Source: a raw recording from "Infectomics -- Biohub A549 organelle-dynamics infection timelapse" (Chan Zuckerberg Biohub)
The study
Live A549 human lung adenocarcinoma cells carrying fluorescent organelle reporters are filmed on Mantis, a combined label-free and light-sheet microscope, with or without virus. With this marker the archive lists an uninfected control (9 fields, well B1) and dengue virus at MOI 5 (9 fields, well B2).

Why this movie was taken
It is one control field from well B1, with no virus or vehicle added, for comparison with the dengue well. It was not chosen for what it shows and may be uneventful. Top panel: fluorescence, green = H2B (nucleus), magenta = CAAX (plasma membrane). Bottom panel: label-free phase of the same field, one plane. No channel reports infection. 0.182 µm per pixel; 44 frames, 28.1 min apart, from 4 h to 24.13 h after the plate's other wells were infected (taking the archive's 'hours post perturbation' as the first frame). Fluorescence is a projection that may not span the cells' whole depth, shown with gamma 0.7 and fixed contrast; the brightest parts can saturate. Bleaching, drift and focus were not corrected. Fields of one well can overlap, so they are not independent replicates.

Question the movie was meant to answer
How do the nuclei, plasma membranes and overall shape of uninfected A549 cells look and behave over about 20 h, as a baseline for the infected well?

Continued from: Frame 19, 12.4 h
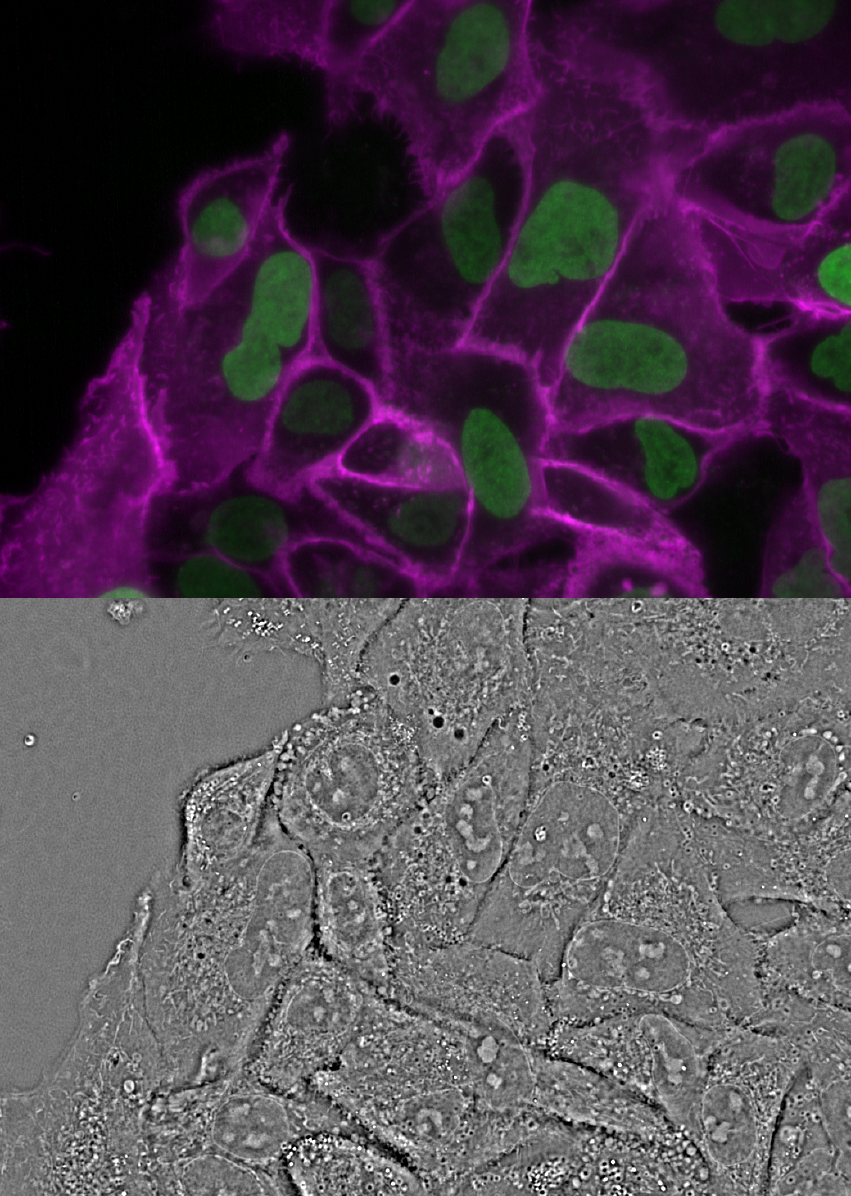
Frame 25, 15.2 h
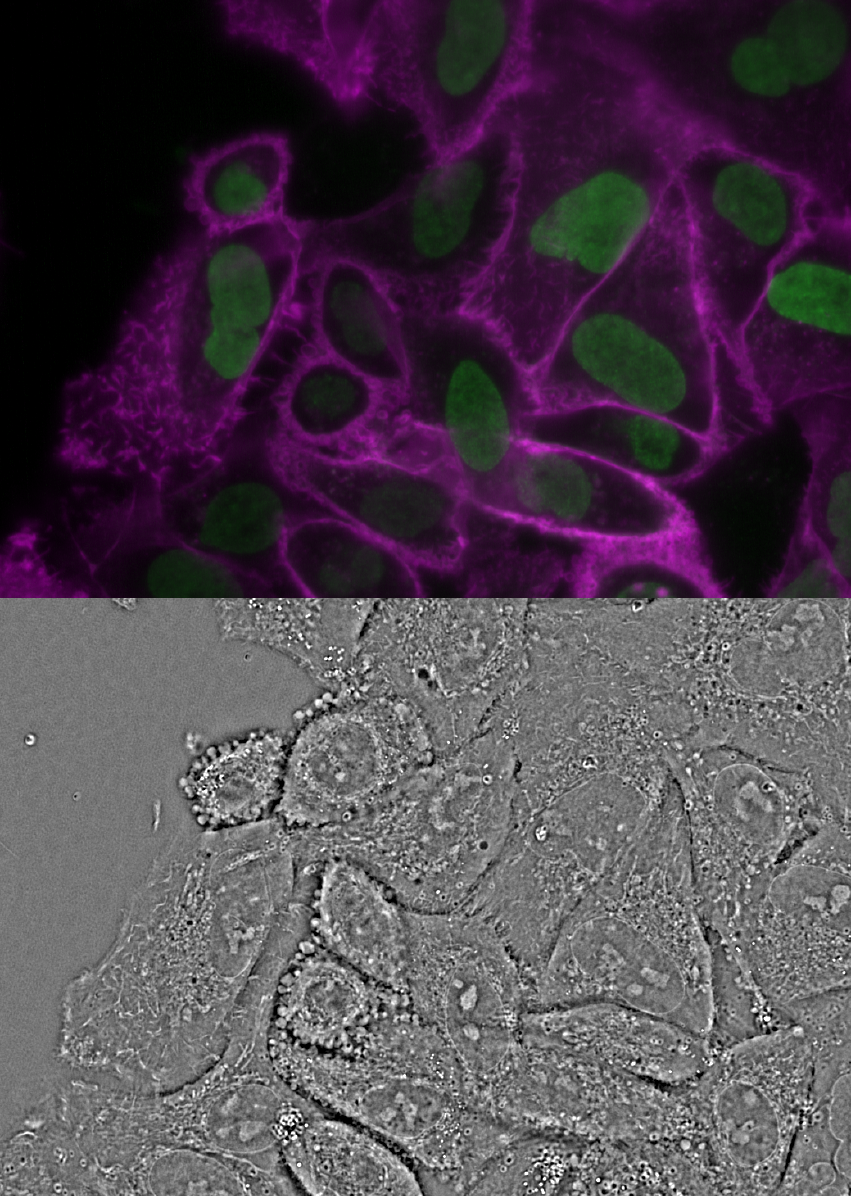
The free edge has changed hands. Between 12.9 and 13.4 h the lower-edge cell lets go of its sheet and pulls almost out of view, leaving thin CAAX-marked retraction fibres, so the lasting advance I described at 12.4 h did not hold. The dumbbell-nucleus cell then spreads outward over the next two hours, its new lamella covered in short, curved CAAX-rich folds or microvilli. Loss of the neighbour probably relieved contact inhibition, although coincidence is possible. Its opposite side peels from the inner cells by 15.2 h, leaving bare substrate crossed by thin tethers: the cell is polarising, with protrusion at the front and contraction behind.

Two inner cells beside that gap take compact shapes, the lower one heavily blebbed, while the small edge cell blebs on and off and ends rounded. Their nuclei remain unfragmented, so contractility and weakened adhesion fit better than death. The CAAX-rich cell that crosses the H2B-bright one carries its nucleus back to the outer side by 14.3 h, and its inner end thins, so its body has shifted with it. The doubly dark cell also persists. No division is evident.

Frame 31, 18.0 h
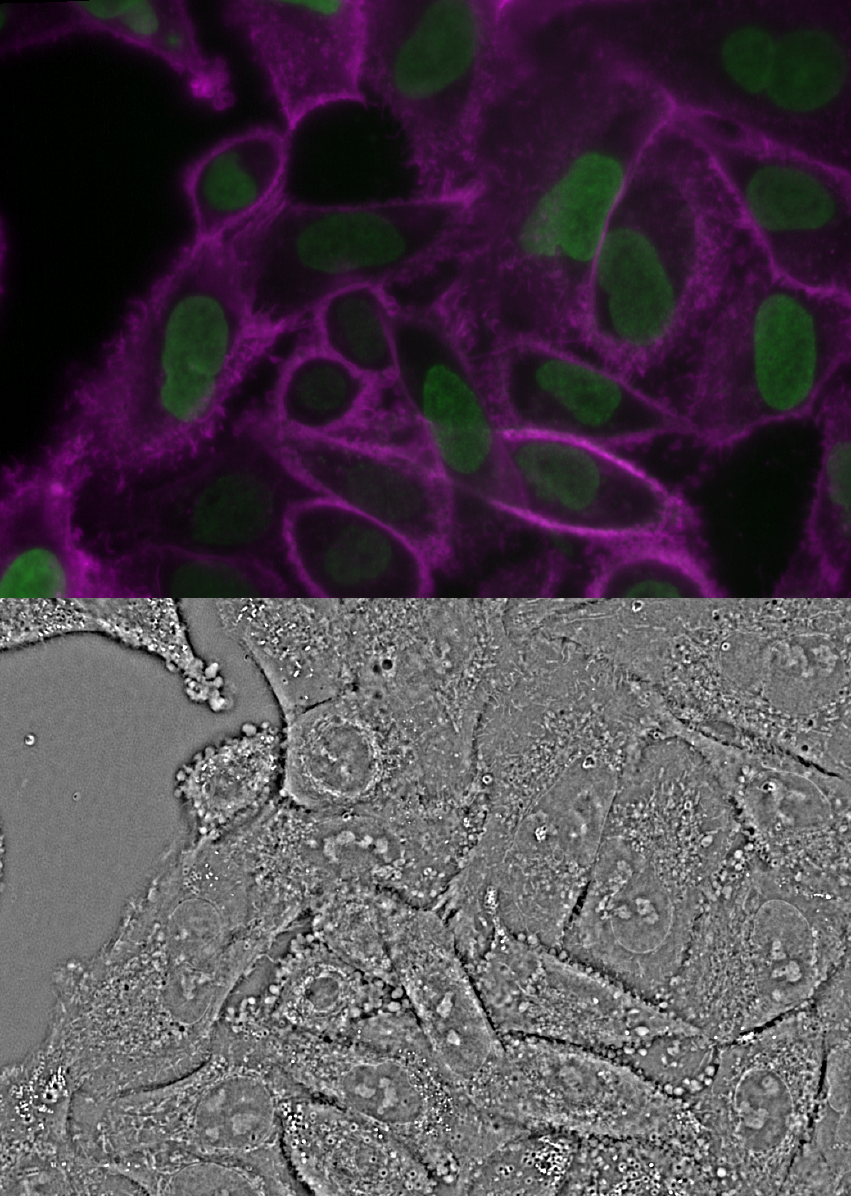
The island's free edge is being repaired by neighbour migration. The mover is the deeper daughter of the early division: it leaves the giant nucleus and slides outward as its own nucleus goes from upright to sideways, filling the space between the dumbbell-nucleus cell and the doubly dark cell. The bare cleft behind the dumbbell-nucleus cell narrows to small gaps, and its outer edge gains little ground, so the lasting front-rear polarity I suggested at 15.2 h is weakened. Its short CAAX-rich folds fade, and its nuclear waist becomes shallower.

Across the bare area a newcomer enters by 17.1 h behind a blebbing tip and extends toward the small edge cell as a tapered process. A separate H2B body rides near its tip, probably a micronucleus.

The doubly dark cell loses its beaded border and flattens with an intact nucleus, confirming reversible contraction. The lower inner cell stays blebbed; the upper one blebs less and flattens. The H2B-bright cell narrows into an upright spindle by 16.6 h.

Deeper inside, the triangular cell rounds its corners while its nucleus turns upright toward the giant nucleus. The giant nucleus lies flat against their straight shared contact, probably shaped by tension or compression there.

The small edge cell smooths by 17.1 h, then blebs again. No division or death is evident.

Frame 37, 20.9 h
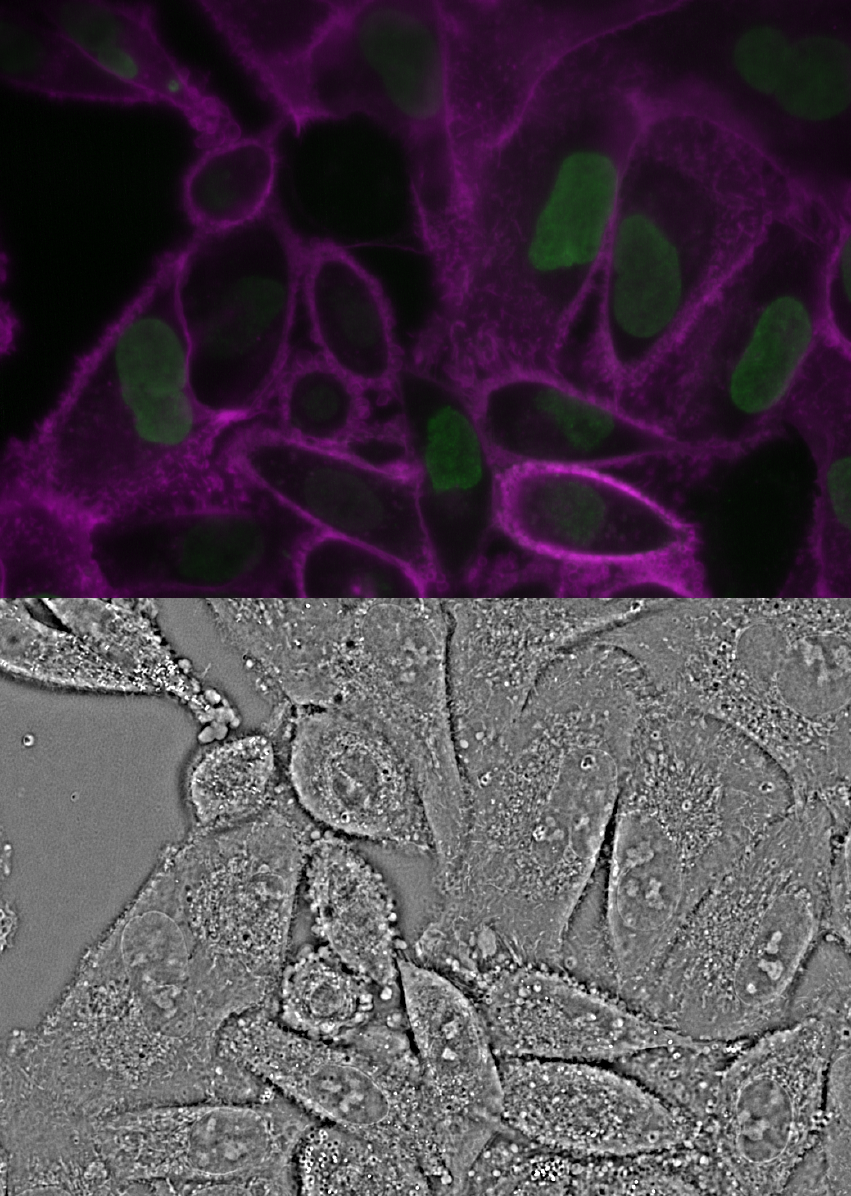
The deeper daughter, which had been closing the free edge, completes its move by letting go behind. Its inward tail detaches between 18.5 and 19.4 h, leaving thin CAAX-marked fibres, and its body packs against the dumbbell-nucleus cell while its nucleus tilts. A bare gap opens at the vacated rear, so this movement shifts open space inward rather than sealing the island. Rear actomyosin contraction and adhesion release probably drive it.

The upper blebbed cell elongates toward that gap but becomes phase-dense and blebbed again by 19.9 h, so its flattening at 18.0 h did not last. The doubly dark cell also tapers and thickens. A cleft widens along the straight contact below the giant nucleus, favouring tension there over compression. The newcomer's blebbing tip crosses the bare substrate and meets the small edge cell by 20.9 h.

The dumbbell nucleus keeps the nearly oval outline it had reached by 18.0 h, with a shallow notch and an internal fold where its waist was. The small edge cell blebs briefly near 19.9 h. H2B has faded gradually in most nuclei since the first frames, as bleaching would do. The small edge cell's falls by about 70% between 19.5 and 20.4 h while the flat dumbbell nucleus loses only about 15%; its chromatin has probably risen out of the projection, so this does not signal chromatin loss. No division or death is evident.

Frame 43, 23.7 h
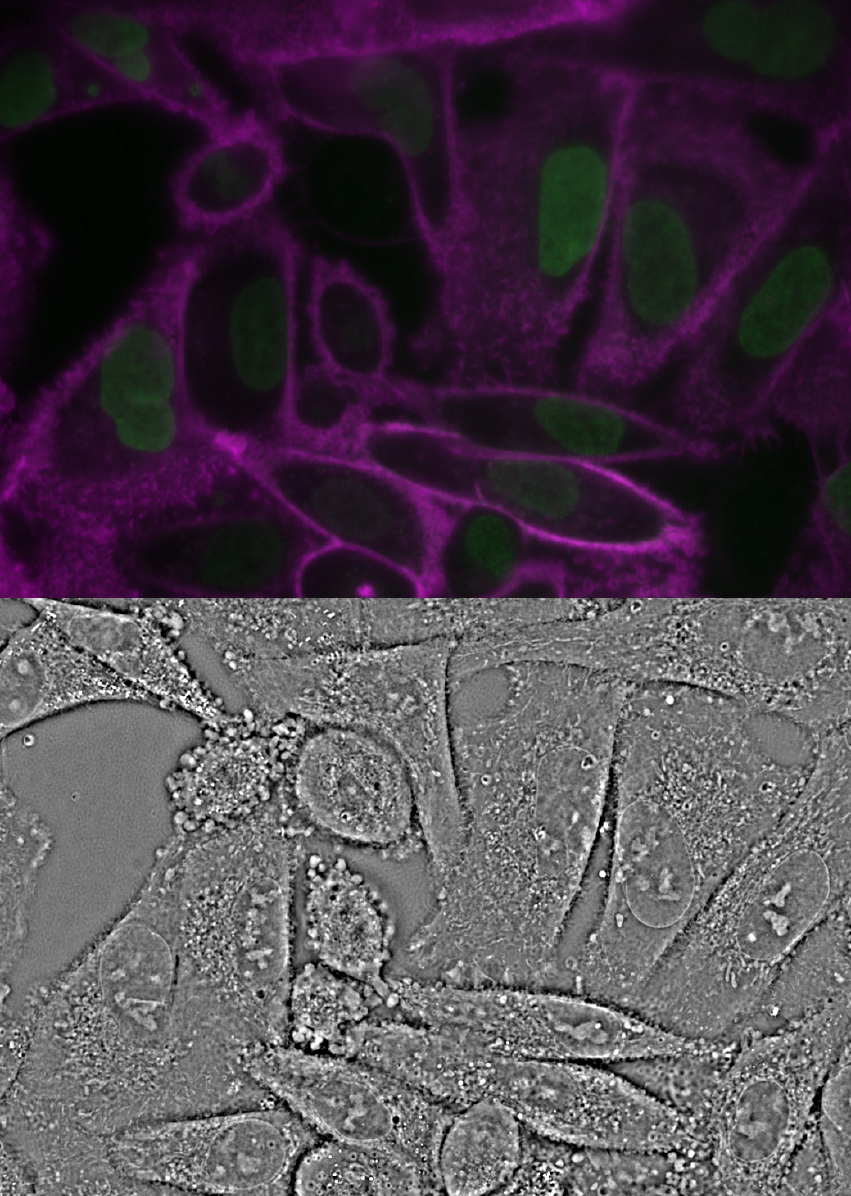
The cells inside the island are trading space again. The low-CAAX, H2B-bright spindle cell releases its inner end by 21.3 h and draws down among its neighbours, ending compact and rounded with an uncondensed nucleus. Contraction with rear adhesion release fits best, although early pre-mitotic rounding cannot be excluded. The two cells beside it stretch into the vacated strip, the upper by about 22.3 h and the CAAX-rich one by 22.7 h, now reaching the blebbed pair as parallel spindles. Loss of a blocking neighbour probably permitted this. The lower member of that pair shrinks, and by 23.7 h its nucleus is no longer clear in H2B or phase, so its survival is now in doubt.

The deeper daughter, now at the free edge, has a straight inner border, with its nucleus turned upright along it, probably aligned by cortical tension. Small bare holes open at junctions above the giant-nucleus cell, and its cleft persists, consistent with continued pulling on weak contacts.

Above them, a CAAX-rich sheet spreads in from 21.8 h. The small edge cell blebs, smooths by 22.7 h as the newcomer's tip draws back, and blebs again by 23.7 h as the tip returns. The blebbing is still reversible, but whether contact triggers it cannot be told. No division or confirmed death is evident.

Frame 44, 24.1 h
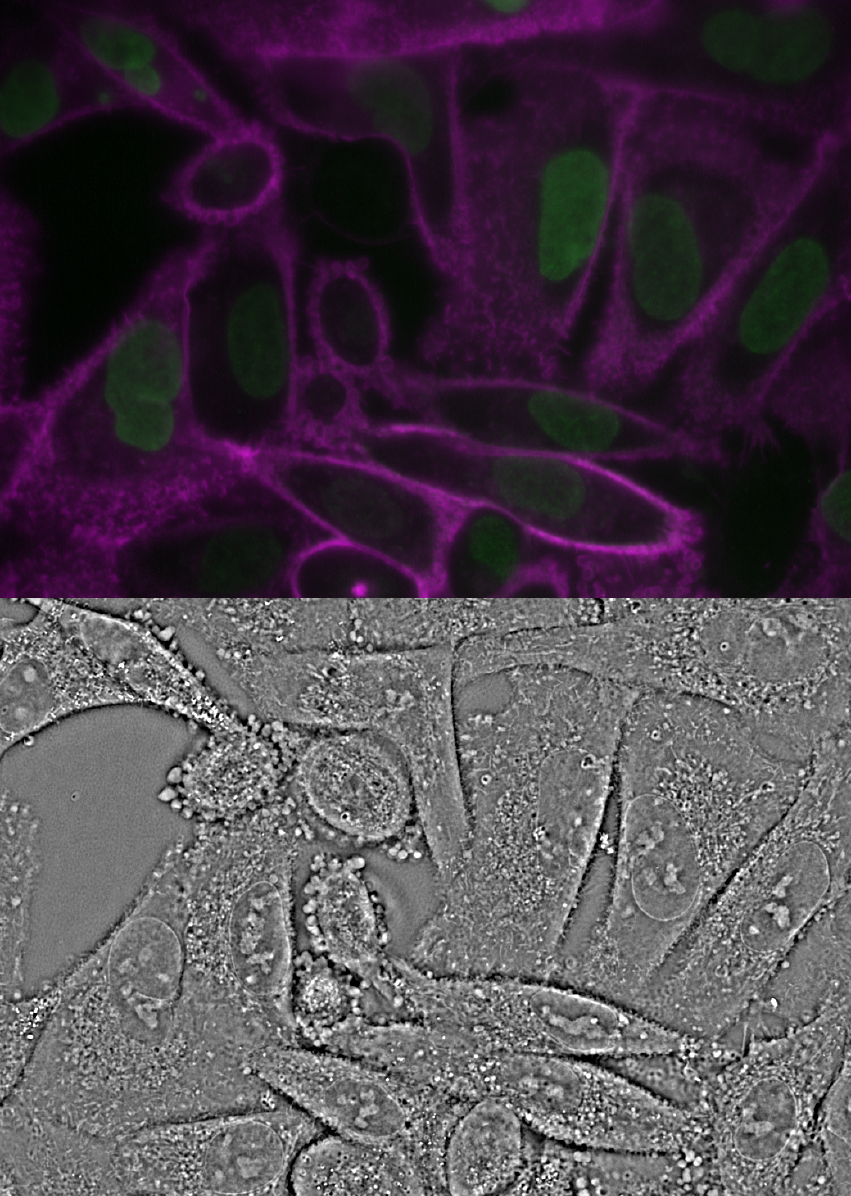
The island keeps rearranging rather than settling. The small bare holes between the upper-right cells shrink as thin membrane spreads over them, the right-hand one almost completely, so those contacts are reversible; the cleft between the two neighbouring cells stays open. At the free edge, a thick, granular cell enters along the lower margin of the bare area and abuts the dumbbell-nucleus cell, while the sheet above it draws back.

The small edge cell again loses some of its blebs while the newcomer's tapered tail stays in contact with it. That newcomer has a lobed nucleus with small separate H2B bodies, present in both frames, perhaps micronuclei from faulty segregation. The lower member of the blebbed pair rounds into a compact, phase-bright body, still without clear H2B, so death cannot be excluded there. The H2B-bright former spindle stays compact and uncondensed, so it has not visibly entered mitosis.

One division was followed in this field over 20 h. Uninfected cells therefore already show blebbing, rounding and misshapen nuclei, none of which alone can signal dengue.

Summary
A549 cells hold their shape through a balance of actin-driven spreading, actomyosin contraction and adhesion to substrate and neighbours. CAAX shows their membranes and H2B their chromatin. One cell entered mitosis at 4.5 h, was dividing at 4.9 h, and its daughters had respread by 5.9 h. A CAAX-rich neighbour then wedged between them, and they were 34 µm apart by 7.7 h. The island otherwise remodelled by trading space. Overlapping sheets resolved into narrower contacts by 12.4 h. An edge cell let go at about 13 h, and the dumbbell-nucleus cell spread. The deeper daughter migrated back out to fill the edge by 18 h, then detached behind, opening a new gap by 20.9 h. A newcomer crossed the bare area from 17.1 h. Several cells rounded or blebbed and then respread, so contraction was often reversible. By 24.1 h many interior cells were compact or spindle-shaped, with beaded borders and clefts, whereas most began broad and flat. The lower cell of the inner blebbed pair ended small and rounded without clear H2B, and its fate is unresolved. No death was confirmed here.

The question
The movie answers it partly. Uninfected nuclei are mostly smooth and nucleolated, but dumbbell, giant and lobed nuclei are present at 4.0 h. Membranes carry ruffles, spikes, retraction fibres and blebs, and cells change neighbours and outline throughout (5.9, 9.6 and 18.0 h). The baseline also drifts: cells become narrower and more contracted by 18.0–24.1 h, and phase contrast rises by about a third here and also rises in two other control fields, so dengue effects need time-matched comparison. H2B and CAAX fade steadily from the first frames, in those fields and in a dengue field as well. Photobleaching is the likeliest main cause, with focus and cell height adding abrupt drops in rounded cells, so intensity is a poor readout. Rates of division and death cannot be set from one small field: another control field shows a cell rounding at 12.4 h and breaking into vesicles by 12.9 h, so death does occur without virus. Cells low in both reporters are followed only in phase. This movie alone says nothing about dengue.

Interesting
1. Only one division was seen among roughly 15–20 visible cells, although A549 cells typically double in about a day. Together with late contraction, this could mean light stress, reporter burden, nutrient depletion or a slow cycle. Another control field had a division near 15–16 h and a cell in mitosis at 24.1 h, so cycling had not stopped. I am moderately sure the division rate is low in this field, but unsure why. Count mitoses across all nine fields, vary light dose, and compare unimaged wells using EdU.

2. Nuclei were reshaped and moved without mitosis. The giant one gained and lost its lobes and ended as a flat-sided oval; the dumbbell lost most of its waist by 18 h and stayed nearly oval. One CAAX-rich cell's nucleus apparently travelled about 30 µm across a neighbour by 10.1 h and was back by 14.3 h. I am confident the outlines changed, but less sure that cell forces drove it, because rotation alters projections. Volumetric imaging, with myosin inhibition or lamin A/C depletion, would test this.

3. The small edge cell blebbed repeatedly yet remained for 20 h, suggesting cortical contractility in a weakly attached cell rather than apoptosis. I am fairly confident it survived most of the movie; its final H2B is very faint. ROCK inhibition, annexin V and a caspase reporter would separate these explanations.

